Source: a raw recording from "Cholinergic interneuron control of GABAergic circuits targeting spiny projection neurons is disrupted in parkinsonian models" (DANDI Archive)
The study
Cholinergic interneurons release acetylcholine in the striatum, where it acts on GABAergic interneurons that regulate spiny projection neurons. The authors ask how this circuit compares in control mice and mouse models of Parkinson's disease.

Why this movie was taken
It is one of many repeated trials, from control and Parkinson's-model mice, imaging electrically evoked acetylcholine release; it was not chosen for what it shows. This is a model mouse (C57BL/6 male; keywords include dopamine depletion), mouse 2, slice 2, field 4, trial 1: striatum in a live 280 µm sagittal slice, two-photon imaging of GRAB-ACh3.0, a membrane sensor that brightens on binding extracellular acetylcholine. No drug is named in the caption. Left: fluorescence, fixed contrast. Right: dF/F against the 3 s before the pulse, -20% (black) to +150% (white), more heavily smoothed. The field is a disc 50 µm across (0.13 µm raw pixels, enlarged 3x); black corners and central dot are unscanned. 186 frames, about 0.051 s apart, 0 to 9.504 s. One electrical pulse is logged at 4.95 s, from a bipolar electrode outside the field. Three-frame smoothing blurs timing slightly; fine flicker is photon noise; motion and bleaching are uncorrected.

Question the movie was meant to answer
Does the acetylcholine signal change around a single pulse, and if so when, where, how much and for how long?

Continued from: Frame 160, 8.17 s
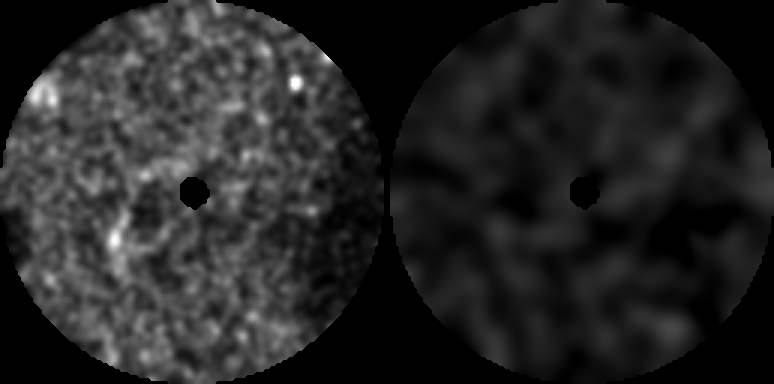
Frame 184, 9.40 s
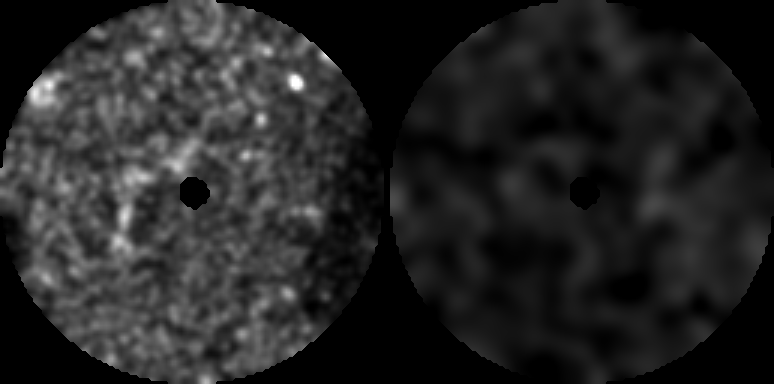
The striatal tissue stays at its acetylcholine baseline to 4.45 s after the pulse, with no second shared burst from the cholinergic axons. Mean dF/F drifts on to about -4%, still at roughly the pre-pulse rate of 0.6-0.7% per second, so bleaching accounts for it without any loss of acetylcholine tone. The low-dF/F area near the sensor-poor edge has broken up by 8.37 s, and a partial ring below the centre at 8.78 s is gone by 8.99 s; both fit noise better than local depletion or release.

Sensor-bearing membrane borders the dark pocket at 8.58-9.20 s, again suggesting a sensor-poor profile. The neurite's straight continuation returns at 9.40 s without a matching dF/F rise.

In this trial, then, one pulse evoked a single field-wide acetylcholine signal that peaked near 44% within about 0.1 s, halved by about 0.24 s and faded by about 0.7 s. Whether dopamine loss altered it requires many control and model trials.

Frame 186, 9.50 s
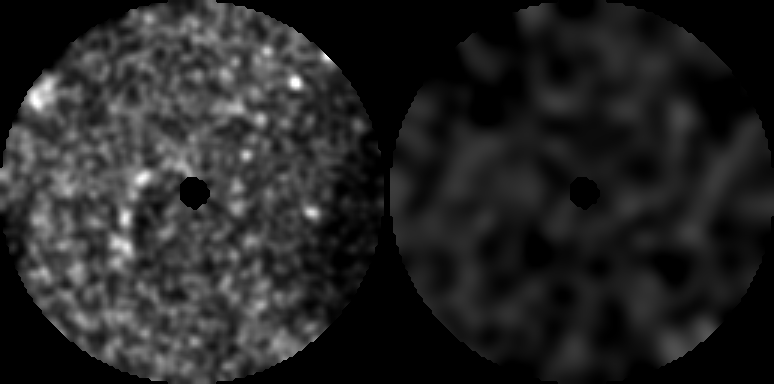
The striatal tissue ends the recording at its acetylcholine baseline, 4.55 s after the pulse, and the cholinergic axons show no late shared burst. Mean dF/F ends near -4%, where the slow bleaching-like drift would put it.

A dF/F streak lengthens beside and into the sensor-poor edge by 9.50 s, and a small bead sharpens near its inner end. Release from a varicosity there is possible, but few photons reach this region, the rest of the streak follows no visible process, and a second streak nearer the centre shifts between frames. The whole field also turns grainier in the last frame, probably because the smoothing has no later frame to average, so noise is likelier. With the movie ending, its persistence can't be tested.

The curved neurite remains while its straight continuation fades, again without matching dF/F, which fits noise. Nothing here changes the earlier reading of one brief, field-wide response that left no resolvable lasting rise.

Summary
Striatal cholinergic interneurons send dense, varicose axons through the neuropil. Their acetylcholine acts on nicotinic and muscarinic receptors until acetylcholinesterase destroys it. GRAB-ACh3.0 reports what reaches the membranes carrying it, not which axon released it.

From 0 to 4.88 s the tissue showed no shared acetylcholine rise above noise, only a slow bleaching-like slide from about +6% to zero; steady tone is hidden in the baseline. Around the pulse logged at 4.95 s, mean dF/F rose across most of the field: about 16% at 4.93 s, in the frame being scanned when the pulse came, 38% at 4.98 s and 44% at 5.03 s. The shock probably fired many axons together. With no plateau, the signal fell to 37% at 5.09 s, 22% at 5.19 s, 11% at 5.29 s and 3-4% at 5.45 s, reaching baseline by 5.65-5.70 s, with a time constant near 0.2 s. This decay probably combines acetylcholine clearance with sensor unbinding, since a drug that inhibits acetylcholinesterase prolongs such signals in other slices [PMC13449880]. To 9.50 s, the axons showed no second shared burst.

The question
Yes. Acetylcholine signal rose once, at the pulse, across most of the field. It peaked near 44% dF/F within about 0.1 s, halved by about 0.24 s after the pulse and ended by about 0.7 s. The centre appeared to lead the rim by up to a frame, but control and other model recordings share this, so it is probably scan order and not a travelling front. The response was weaker along the curved neurite and at the sensor-poor edge, where the display also damps change.

The movie answers clearly whether, roughly when and how much, and partly where: 4.93-5.03 s shows the rise and 5.09-5.70 s the decay, against the flat frames before. Smoothing and scan order blur onset, and noise limits local readings. The matching response at the pulse in four other recordings makes coincidence unlikely. One trial cannot show a Parkinson's-model effect: this peak was the smallest of five compared, but another field of the same slice reached about 94%, and two control trials gave about 56% and 87%.

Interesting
1. The curved neurite rose almost with the neuropil to about 34% at 4.98 s, then fell to 13% by 5.09 s while nearby neuropil held about 35%. It may meet acetylcholine only briefly, or carry sensor inside the cell that transmitter cannot reach; a brief focus shift could contribute. I am fairly confident of the difference, not of its cause. Averaging trials, adding a structural marker and applying saturating acetylcholine would separate these.

2. The field brightened broadly, with modest place-to-place differences of several percent that partly repeated between frames around the peak. Overlapping release from many varicosities, with diffusion, could produce this, as could uneven unresponsive background. I am confident of the breadth, but smoothing and slow sampling could hide point sources. Faster line scans with labelled cholinergic axons and weaker stimulation would test it.

3. No undershoot or rebound followed (5.70-9.50 s). The sag to about -4% continues the pre-pulse drift at the same rate, so bleaching explains it. Perhaps the interneurons did not pause, or tone was too low for a pause to show. Unstimulated trials, a muscarinic antagonist to reveal basal sensor occupancy, and cell-attached recordings would help.

